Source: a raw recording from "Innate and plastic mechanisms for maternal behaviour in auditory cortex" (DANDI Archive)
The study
The authors image calcium in excitatory or inhibitory neurons of the auditory cortex of female mice while playing pure tones, recorded pup distress calls, or calls morphed to be faster or slower. They ask how much of the cortex's sensitivity to pup calls is innate and how experience with pups and oxytocin shape it.

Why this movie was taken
It is one of many recordings, made across animals, co-housing stages and sound sets. This C57BL/6 virgin female was co-housed with a mother and litter, tested for retrieval every 12 hours, and imaged when she had just begun to retrieve pups. Pup calls with changed intervals between syllables were played; sound times are not stored. One grey panel shows in vivo two-photon imaging of a calcium indicator (type not recorded) in excitatory neurons; a cell brightens as calcium rises with firing. The clip is 232 frames over 59.14 s (about 3.9 frames per second), from raw frames 551-784 of 820. It has a 3-frame (0.8 s) running mean, light smoothing and fixed contrast (gamma 0.7), with no motion or bleaching correction. Scale is not recorded; the view may be rotated or mirrored. It was not chosen for its content and may be uneventful.

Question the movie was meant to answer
Do excitatory neurons in auditory cortex change their calcium signal while tempo-morphed pup calls are played at this stage, and which ones?

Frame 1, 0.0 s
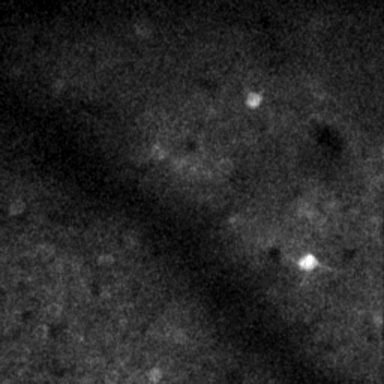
This is a patch of auditory cortex in a virgin female that has just begun retrieving pups, and most of its excitatory neurons look quiet. These cells, probably layer 2/3 pyramidal neurons, receive sound-driven input from thalamus and other cortical neurons. When they spike, voltage-gated channels admit calcium, which the indicator binds, so the soma brightens quickly and fades as calcium is pumped out. Cortical inhibition normally keeps such firing sparse and brief. The experiment asks whether pup calls with altered syllable intervals still recruit these cells, and so how tightly their responses are tuned to call tempo.

Most somata barely stand out from the neuropil, the mesh of dendrites and axons, and a few show as faint rings, as expected when indicator fills cytoplasm but not nucleus. Two neurons are far brighter. The brighter one, on the same side of the broad dark band as the other, also shows thin processes, probably proximal dendrites. They could be firing, but heavy indicator expression or an unhealthy, indicator-filled nucleus would look the same in one frame; only a rise and fall would tell. The dark band is probably the shadow of a blood vessel at the surface, and the smaller dark patches probably vessels or unlabelled cells.

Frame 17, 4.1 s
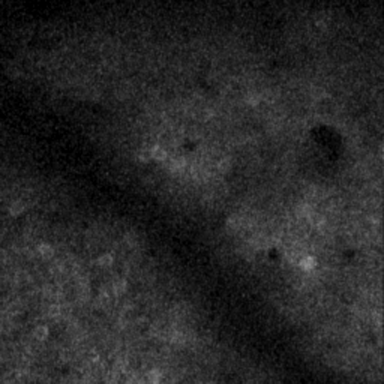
Both bright neurons are coming down from bursts of firing that began before the clip. Once spiking slows or stops, calcium channels close, pumps and exchangers clear calcium from the cytoplasm, and the indicator gradually lets go of what it bound. The brighter soma drops most within the first second or so, then fades more slowly and remains modestly above the neuropil at 4.1 s, its dendrites no longer visible. The other soma dims steadily until it almost merges with its surroundings. Both fall with a time constant near 2 s.

This fall weakens the earlier alternative of heavy expression or an unhealthy, filled nucleus. A focus shift could contribute, but nearby vessels and several faint ring-like somata stay recognisable, so falling calcium explains it better.

The overlapping decays suggest that the two cells shared a recent drive, perhaps a pup call, though spontaneous activity is equally possible without sound times. Only small, brief rises join them: a ring-like cell across the shadow brightens at about 1 s, and a neuron at the field edge on the bright cells' side at about 1.8 s. Activity remains sparse.

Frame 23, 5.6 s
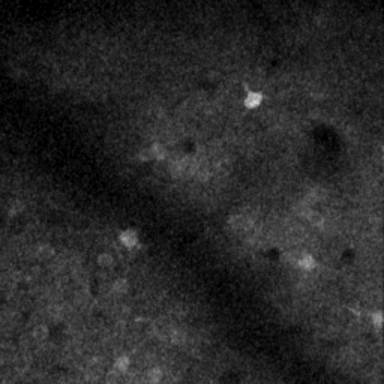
A new round of firing recruits four excitatory neurons within about a second. A soma on the far side of the vessel shadow from the first two bright cells rises at about 4.4 s with a thin process and begins to fade by 5.4 s. A neuron beside the shadow, on that same far side, climbs from 4.9 s and then levels off. Across the shadow, the dimmer of the two cells that were bright at the start fires again: almost lost in the neuropil at 4.1 s, it rises slightly, then sharply after 5.1 s, and is now the brightest. A fourth, at the field edge, appears by 5.4 s. Processes light up with the last two cells, probably because back-propagating spikes open dendritic calcium channels.

The tissue texture changes slightly, so a small focus shift may contribute, but large rises in single cells and one early decay fit separate calcium transients better. The first cell clearly leads. The other three rise within about half a second of one another, too close for the 0.8 s averaging to order securely. A shared call could recruit them, or chance; sound times would decide. Most cells stay quiet, so recruitment remains sparse.

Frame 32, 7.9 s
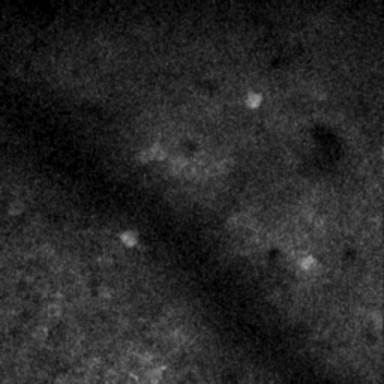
Most of the recruited neurons wind down, but the one bordering the vessel shadow probably fires again. After dipping to about 6.7 s it climbs by roughly 70% to its highest level near 7.4 s, then eases slightly, while the other bright cells do not rise with it. A second group of spikes in this one neuron explains that better than a change of focus.

The brightest soma dims from about 5.9 s and then holds a plateau from about 7 s, which may mean that a little spiking continues. Its process is lost by about 6.7 s while the soma still glows. Thin dendrites have more membrane per volume, so pumps probably clear their calcium faster, though a dim process also sinks into the neuropil sooner. The neuron at the field edge fades almost completely, along with its process. On the same side of the shadow, the cell beside a small dark patch, the brighter of the two at the start, brightens modestly to about 6.1–6.4 s, then eases back.

Short processes appear at the edge by 7.7 s, but nearby ring-like cells change too, so a small focus shift may explain these. No broad wave of recruitment follows, so activity stays sparse, and its link to the calls remains open.

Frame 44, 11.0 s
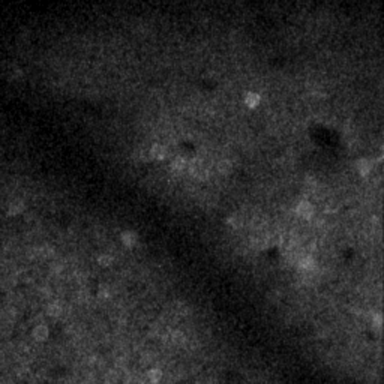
The earlier bursts are running out as a new, small round of firing probably begins. The three brightest somata fade, although the one farthest from the shadow first regains a little signal near 8.9 s, perhaps from a few more spikes. The one across the vessel shadow from the other two loses most of its contrast by 11.0 s, while the one farthest from the shadow stays brightest. Pumps and exchangers are clearing their calcium, and the uneven pace probably reflects how many spikes each fired and when.

From about 10.5 s, a neuron near the large dark patch brightens with a process running to the field edge, and by 11.0 s a second soma stands out between it and the fading cell beside the small dark patch. Two onsets so close together could mean shared input, perhaps from a call, or chance.

The dark patch changes outline and ring-like cells sharpen at the same time, so a focus shift may add to both rises. The second, seen only at 11.0 s, is the less certain, and whether it goes on to decay would help decide.

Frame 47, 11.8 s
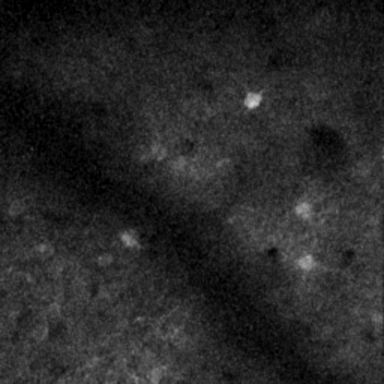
Four excitatory neurons fire almost together on both sides of the vessel shadow. The soma between the large dark patch and the cell beside the small one leads, climbing from near baseline at 10.7 s to its full level by 11.5 s, where it holds. The soma farthest from the shadow and the neuron across the shadow turn upward at about 11.2 s, and the cell beside the small patch by 11.5 s. The farthest soma more than doubles its signal by 11.8 s. Spikes are again admitting calcium faster than it is cleared.

The tissue shifts slightly at the start: the large dark patch shrinks at 10.5–11.2 s and fine processes appear. But the patch has its usual breadth again by 11.5 s, and ring-like cells elsewhere keep their shape, while two of the four neurons go on brightening and the leading one holds. Movement may have sharpened the onset, but probably did not cause the rise. The neuron by the large dark patch fades as the patch recovers, so its earlier rise looks more like motion than firing.

Onsets within about half a second could reflect a shared sound-driven input, perhaps a call, or chance.

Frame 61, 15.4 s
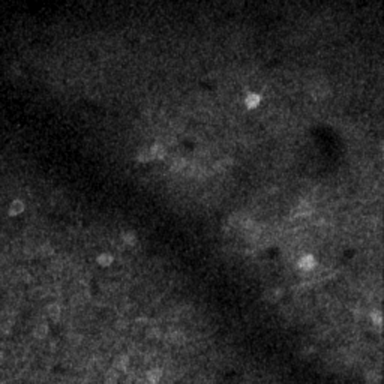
Two excitatory neurons fire in turn on opposite sides of the vessel shadow as others of the previous round wind down. Across the shadow, a ring-like cell beside the fading one brightens abruptly between 12.8 and 13.3 s, peaks near 13.6 s and loses about half of that within half a second, then partly recovers. The cell beside the small dark patch keeps climbing to 12.8 s, eases, and rises again to a peak near 14.3 s. Thin processes join its soma from about 14.0 s, probably dendrites invaded by back-propagating spikes, and it dims by 15.4 s. Peaks in single cells, while neighbours stay level or fall, fit spike bursts followed by calcium clearance better than focus drift.

The ring-like cell's neighbour drops mostly by 12.8 s. The soma below the large dark patch fades steadily into the neuropil by 14.8 s, which supports its earlier rise as a real transient. The soma farthest from the shadow peaks at about 12.3 s, falls by almost half to 14.8 s, then rebounds by 15.4 s with short processes, probably from new spikes.

By 15.4 s another ring-like cell and a field-edge neuron stand out, but fine processes emerge elsewhere too, so a depth change may contribute. Recruitment remains sparse and staggered.

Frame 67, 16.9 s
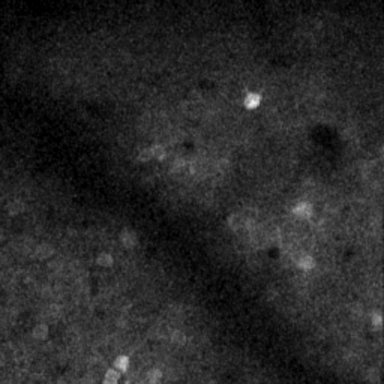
A fresh, staggered round of firing recruits several excitatory neurons as one winds down. Across the vessel shadow, a soma near the field edge brightens abruptly at 15.6 s with a long thin process, probably a dendrite invaded by back-propagating spikes, and peaks near 16.1–16.4 s. Its process fades before the soma, and an adjoining neuron lights up by 16.6 s. On the opposite side, the soma farthest from the shadow continues the rise begun at about 15 s and peaks near 16.6 s as one of the brightest cells, while the field-edge neuron and its process brighten by 15.9 s, then dim. The overlap could reflect shared drive, perhaps a call, or chance.

The soma below the large dark patch rises again from 16.4 s while the cell beside the small patch fades. Opposite changes in neighbours favour separate calcium dynamics, although a ring-like cell and fine processes disappear, so a small depth shift may contribute. One lost process runs past the cell beside the small patch without joining it, so it belongs to another neuron.

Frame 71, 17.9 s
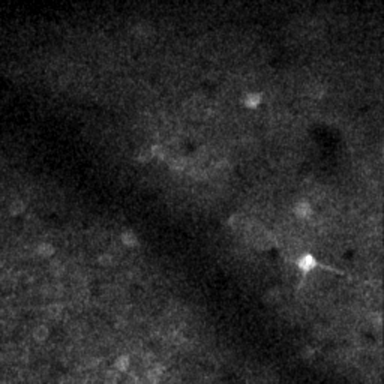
The neuron beside the small dark patch is firing a strong new burst while most other recently active cells wind down. Its soma brightens steadily from 17.2 s and is still climbing at 17.9 s, now the brightest cell. One process appears faintly at 17.4 s and a second by 17.7 s, both joining the soma. They are probably dendrites into which back-propagating spikes admit calcium. The ramp suggests several spikes adding calcium faster than pumps remove it, although the running mean also stretches a sudden onset.

The soma below the large dark patch, the one farthest from the shadow and the pair across it all fade, so a common focus change cannot easily explain this single large rise. A small depth shift may still hasten some losses, because ring-like cells across the shadow fade or sharpen individually. Firing thus remains sparse and staggered, with no shared onset to suggest a common call response.

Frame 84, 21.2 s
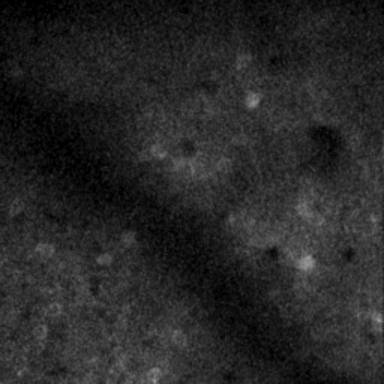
The neuron beside the small dark patch stops its strong burst and clears the calcium it took in. Its soma and both dendrites are bright until about 18.4 s, and the dendrites then fade by 18.9 s and are almost gone by 19.5 s. The soma dims steadily, with a time constant of about 1.7 s, until it is only modestly above the neuropil at 21.2 s. This repeats the earlier order of process before soma, as expected if thin dendrites clear calcium faster, though they also sink into the background sooner. The dark patches beside it stay recognisable, so a focus shift alone is an unlikely cause.

As it decays, the soma farthest from the shadow fires a separate burst. It sinks to 18.9–19.2 s, then almost triples by 19.9 s with a short process, and has fallen back by 20.7 s. Across the shadow, a small soma brightens from 18.7 s and eases after 20.2 s while its neighbour nearer the shadow fades. The two rises overlap within about a second, so shared input is possible, but activity otherwise passes from cell to cell without an onset common to the field.

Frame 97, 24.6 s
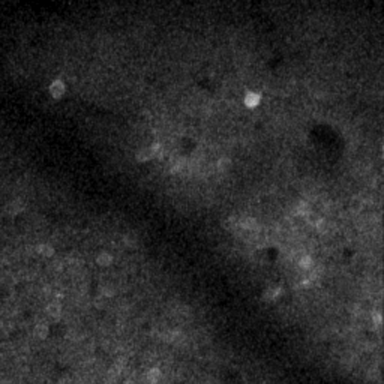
Two excitatory neurons on the same side of the vessel shadow begin firing about half a second apart after a quiet spell. The soma farthest from the shadow sinks to its dimmest at 22.3-23.0 s, then brightens by 23.6 s, peaks near 24.1 s and remains high. A cell at the shadow's border, hidden until now, shows faintly at 24.1 s and as a clear ring at 24.6 s, as cytoplasmic calcium rises around an indicator-poor nucleus. The first rise precedes most of the change in tissue texture, so renewed spiking is its likeliest cause.

The second is less certain. By 24.6 s the large dark patch looks rounder, and small bright spots, perhaps processes or edges of somata, emerge near the cell beside the small patch, so another depth is probably being sampled. That cell keeps dimming as its calcium clears. The close onsets could reflect shared drive, perhaps a call, but most cells stay quiet.

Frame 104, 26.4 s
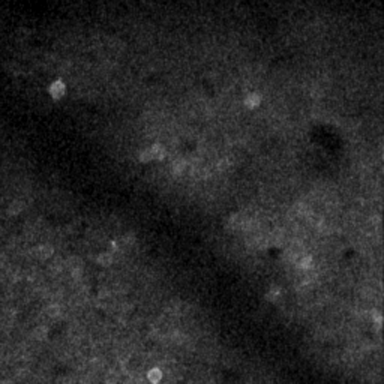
Firing passes to an excitatory neuron across the vessel shadow as an earlier burst winds down. This neuron, at the field edge, is only faint until 26.1 s and then stands out abruptly as a bright ring at 26.4 s. A burst of spikes probably let calcium into its cytoplasm around the indicator-poor nucleus. Its neighbours do not brighten with it, which argues against a focus shift, but the rise has only just begun and a slower decay would make the case. The soma farthest from the shadow dims mostly by 25.6 s, then more slowly, as expected when spiking stops and calcium is cleared.

The cell at the shadow's border stays bright and its centre fills in. That persistence does not settle whether it is firing, because the tissue has not returned to its earlier depth: fine texture across the field has matched the first 20 s slightly less well since about 24.5 s. Sustained calcium, or a slice through a cell that simply was not in view before, would both keep it bright. Onsets nearly two seconds apart still give no sign of a common call response.

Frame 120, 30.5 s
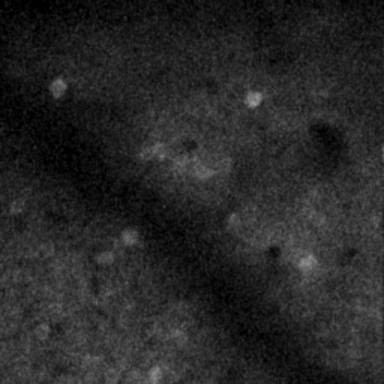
Several excitatory neurons on both sides of the vessel shadow dim together and then regain signal together. The field-edge neuron across the shadow peaks at about 26.9 s and loses most of its signal by 27.6 s, but it climbs again to about 28.9 s before fading to a faint remnant at 30.5 s. On the opposite side, the soma farthest from the shadow and the one at its border dip to 27.6 s and recover by 28.4–28.9 s. The neuron beside the shadow on the field-edge neuron's side, active earlier in the movie, emerges around 28.4 s, is clear by 29.2 s and persists.

A second group of spikes from shared drive, perhaps a call, could lift all four. However, a small bright spot beside the last soma vanishes as it appears, so a small depth shift probably contributes, and cannot be separated from firing while the rises coincide.

The cells then part: the farthest soma dips and is brighter again at 30.2–30.5 s, while the border cell and the field-edge neuron fade. That divergence is better evidence for separate calcium changes than the shared rise.

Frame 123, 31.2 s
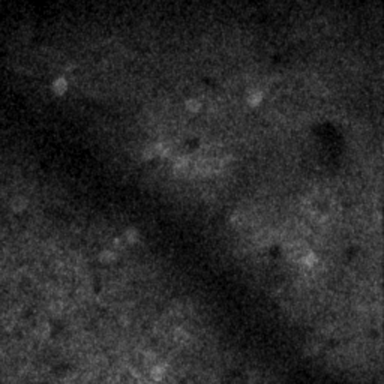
The cortex begins to move through the imaging plane, so which excitatory neurons are lit now depends on depth as well as firing. From about 30.5 s the quiet ring-like cells across the vessel shadow, which kept their outlines through the earlier activity, lose them together, and the curved, cell-like edge below the shallow dark patch blurs by 30.7 s. Cells that fire independently would not all change shape at once.

The soma farthest from the shadow dims steadily from 30.5 to 31.2 s. Calcium clearance would do this, but so would leaving the focal plane. A new cell, between it and the border neuron, is not distinct at 31.0 s and stands out as a faint soma at 31.2 s. It may be starting to fire, or may have just been brought into view; a decay while the tissue holds still would favour firing.

Across the shadow, the soma that emerged at 28.4 s fades as the small spot beside it returns. This mirror-image exchange fits focus movement better than firing. Nothing here can be tied to a call.

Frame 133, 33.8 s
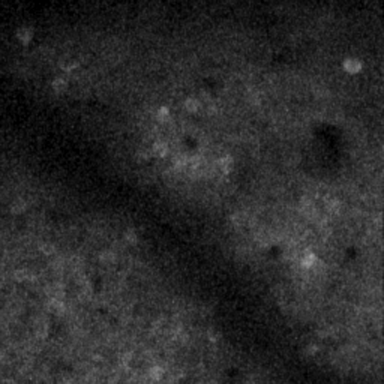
The imaged plane now lies at a different depth of the cortex, and with it the set of excitatory neurons in view has changed. The quiet ring-like cells across the vessel shadow are least recognisable near 32.1 s and recover only partly. Over the same two seconds the old farthest soma fades almost completely, the border neuron dims to a faint ring and both somata across the shadow fade. Their loss together is better explained by leaving the plane than by several neurons falling silent at once, though calcium clearance may add to it.

Other cells come into view. A neuron still farther from the shadow shows by 32.5 s, stands out at 33.0 s and is bright to 33.8 s. A soma along the shadow, beyond the border neuron, emerges gradually, and a small bright spot and a patch near the shadow appear by 33.8 s. They may be firing too, since an inactive cell is usually faint, but their onset cannot be read as a calcium rise while the plane is moving.

The neuron that appeared at 31.2 s brightens to 31.7 s, fades, then flickers. Sparse or coordinated recruitment cannot be judged across this shift.

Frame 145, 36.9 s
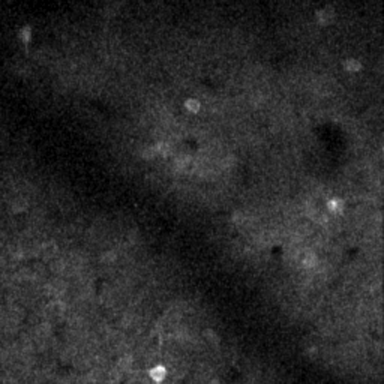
In the displaced plane, two excitatory neurons on opposite sides of the vessel shadow fire near-coincidentally after a different soma has lit up. This soma lies just beyond the one below the large dark patch, farther from the shadow. It emerges by 35.3 s, brightens by 35.8 s and stays high, probably as repeated spikes keep calcium entry ahead of clearance. Near the small, shallower dark patch, the neuron first seen at 31.2 s returns as a faint ring at 36.4 s and is clear by 36.9 s. Across the shadow, the field-edge soma is dim until 36.4 s, then abruptly becomes the brightest cell at 36.9 s. Thin processes light up with it, probably dendrites invaded by back-propagating spikes.

The tissue has nearly stopped moving by this time, and the field-edge neuron was visible at both depths, so its steep rise is best read as a real burst. The ring and the new soma are less secure, because neither was in view before the shift. The neuron that lit up at 33.0 s peaks near 34.5 s, then dims to a modest glow, and the soma along the shadow beyond the border neuron peaks near 35.7 s. The two late onsets could reflect shared drive, perhaps a call, or chance.

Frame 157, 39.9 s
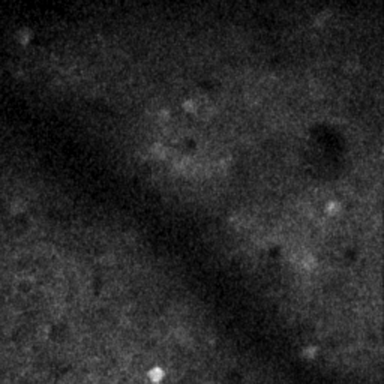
Firing passes to an excitatory neuron at the edge of the vessel shadow, on the side of the dark patches, while the field-edge burst across the shadow winds down. This soma showed weakly around 34–36 s, is barely visible at 37.9 s, begins to show at 38.4 s and is clear by 38.9 s, with thin processes extending from its neighbourhood. These are probably dendrites invaded by back-propagating spikes, and they are lost by 39.9 s while the soma has dimmed only modestly, repeating the process-before-soma order.

The field-edge soma loses its processes by about 37.9 s, stays bright to 38.9 s, then dims, which supports a burst followed by calcium clearance. The soma that emerged at 35.3 s beyond the large dark patch's lower neighbour fades slowly.

The ring near the small, shallower patch flickers and weakens as small spots emerge beside it, and the neuron that lit up at 33.0 s flickers before nearly vanishing. The tissue is still displaced and starts to drift back after about 39 s, so depth probably contributes to both. A lone onset about two seconds after the last pair gives no sign of a common call response.

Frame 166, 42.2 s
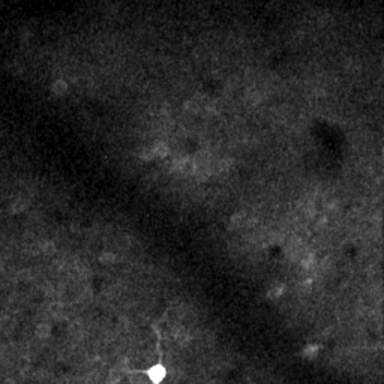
The field-edge neuron across the vessel shadow fires again, in what looks like its strongest burst so far. Its fading soma brightens sharply by 40.5 s and stays at the display's ceiling to 42.2 s. Two processes become clear by 41.0 s and are easily followed to 42.2 s, one of them forking. They are probably dendrites into which repeated back-propagating spikes keep admitting calcium faster than it is cleared. A depth shift alone poorly explains so large a rise in one cell.

Across the shadow, the soma that lit up at 35.3 s fades into the neuropil by about 41.5 s, as expected when spiking stops, and a small corner soma brightens at 40.5 s, then disappears.

By 42.0 s, two small bright profiles near the shadow and a more distant ring along its border emerge almost together. The ring is the border neuron of 24.6–31 s, and one profile lies where a small spot appeared with it at 24.6 s. Their joint return suggests that the cortex is passing back through that intermediate depth, although shared drive, perhaps a call, remains possible.

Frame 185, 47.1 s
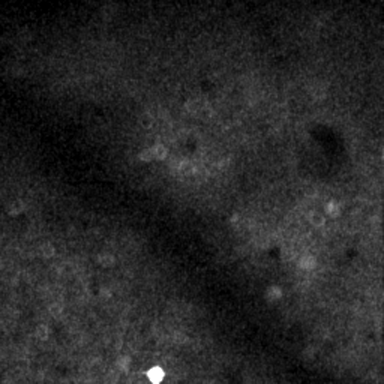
The cortex settles back toward its first imaging depth while the field-edge neuron across the vessel shadow probably keeps firing. Its soma stays at the display's ceiling throughout, although that ceiling could hide a slow decline. Its persistence through the change of depth argues that the high calcium is real. Its processes weaken, return by 45.6 s and are nearly lost at 47.1 s, so dendritic calcium or imaging depth is varying. Beside it, the neuron that fired at 4.4 and 16 s brightens to 46.3 s, then dims.

On the opposite side, a soma at the shadow's border fades by 43.8 s, then is bright at 45.6 s with a process aimed at it. The process is lost by 47.1 s while the soma still glows, as in earlier bursts. It runs through one of the two small profiles of 42.0 s, so those were probably one neuron's soma and dendrite.

Quiet ring-like cells across the shadow regain their outlines by about 47 s, and cells seen only in the displaced plane fade, including the soma nearest the shadow's end. The soma of 35.3 s brightens by 43.0 s, disappears by 45.6 s and returns beside a crisp ring at 47.1 s, so depth probably gates it.

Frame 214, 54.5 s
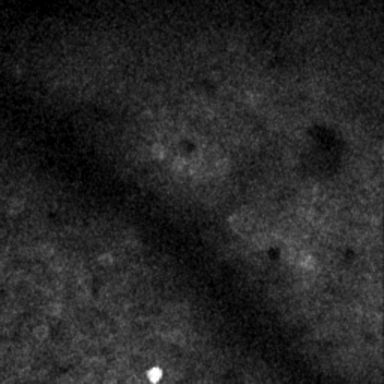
The field-edge neuron across the vessel shadow is probably ending its long burst. Two processes are clear at 48.4 and 49.7 s and lost by 50.7 s, while the soma stays at the display's ceiling and its saturated area shrinks from about 51 s, to roughly half by 54 s. Dendrites again fade before the soma, as expected when back-propagating spikes slow and stored somatic calcium clears. Remaining near the ceiling for about 14 s suggests sustained firing and a heavy calcium load rather than one brief volley.

With the tissue back near its first depth, two neurons active early in the movie fire again, briefly and separately. The soma that was brightest on the dark-patch side until the shift is bright at 48.4 s and fades by 50.7 s. The neuron on the shadow's opposite border stands out as a ring at 50.7 s and is nearly gone by 53.3 s. Their long absence since about 32 s therefore cannot be read as silence. The border soma seen at 47.1 s weakens, returns at 49.7 s and disappears.

The soma of 35.3 s fades by 49.7 s, while the cell beside the small patch keeps a modest glow. After 52 s no new cell clearly joins, leaving no shared call-like onset.

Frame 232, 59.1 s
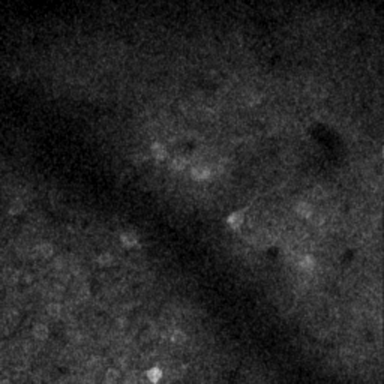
After a lull of about two seconds, excitatory neurons fire in two small, near-coincident pairs while the field-edge neuron across the vessel shadow clears its calcium in steps. That neuron drops below the display's ceiling by about 55.6 s, partly rebounds to 57 s, perhaps from a last few spikes, and then falls to about half its peak by 59.1 s. This supports the end of a long burst rather than a permanently indicator-filled cell.

Between 56.8 and 57.6 s, a soma below the small, shallower dark patch brightens sharply with a short process, probably a dendrite. The process is lost by 58.4 s while the soma dims more slowly, the same order as before. The soma below the large dark patch, the one that fired at 11 and 17 s, rises alongside and eases by 59.1 s. By then, a neuron at the shadow's border lights up with a long thin process, and another brightens across the shadow.

Quiet ring-like cells keep their outlines throughout, so depth drift is an unlikely cause of either pair. Shared input, perhaps calls, could pair these onsets, or chance. Without sound times, tuning to call tempo remains unresolved.

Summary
In auditory cortex, thalamic and local input drives excitatory neurons to spike, and inhibition normally keeps that firing sparse. Spikes admit calcium, the indicator brightens, and pumps and exchangers then clear it, here with time constants near 2 s. Small sets of neurons fired while most stayed near baseline. Two bursts were already decaying at 0 s. Three neurons rose within about half a second near 5 s and four near 11 s; further transients followed to 20 s. The soma that was farthest from the vessel shadow fired repeatedly, at about 5.9, 12, 16.6, 19.9 and 24 s, and the neuron beside the small dark patch most strongly at 17.2–18.4 s.

The cortex then moved. Slight from about 24.5 s, the shift became large after 30.5 s and reversed by about 47 s; two other recordings of this mouse showed none as large. Several early cells disappeared, six others were prominent only then, and at least two early cells fired again at 48–50 s. That change of cast is therefore mostly a change of depth. The field-edge neuron across the shadow was visible throughout: it fired at about 26.4 and 36.6 s, stayed near the display's ceiling from 40.5 to 54.5 s, then fell. Two small pairs brightened near the end.

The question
This movie answers the question partly: it shows which neurons changed, but not whether calls caused it. The clearest are the neuron beside the small dark patch (bursts at 0, 14.3 and 18.4 s), the repeatedly firing soma farthest from the shadow (0–25 s), the soma below the large dark patch (11, 17 and 57 s) and the field-edge neuron. Cells seen only from 31 to 47 s are weaker candidates, and absence then is not evidence of silence. The grouped onsets near 5 and 11 s could be call responses, but clustering of onsets was not clearly beyond chance. Without sound times and call tempos, evoked firing, spontaneous firing and tempo tuning cannot be separated, nor can one recording show an effect of retrieval experience.

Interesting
First, the field-edge neuron stayed near the ceiling for about 14 s. In mice trained on a sound, about 5% of layer 2/3 auditory neurons answer it with prolonged bursts (PMC7459331), but repeated input, unusual excitability or slow clearance could also explain this one. I am fairly sure calcium stayed high, because it did so across the change of depth, but not why. Unsaturated raw traces and targeted electrical recording, with and without sound, would separate these.

Second, processes often faded before their somata, for example at 18.4–19.5 and 56.8–58.4 s. Faster dendritic clearance could uncouple dendritic from somatic calcium. I am moderately sure of the order but less sure of the cause, because dim processes sink into the neuropil sooner. Fast volumetric imaging with background-corrected decay fits would test it.

Third, the depth shift lasted about 16 s, long enough to look like one ensemble replacing another. Axial shifts of several micrometres are known in behaving mice (PMC7318612). I am confident of the shift, because quiet cells changed shape together, but not of its size or cause. A second, calcium-independent label would track depth, and show whether the animal's movements to the calls produced it.

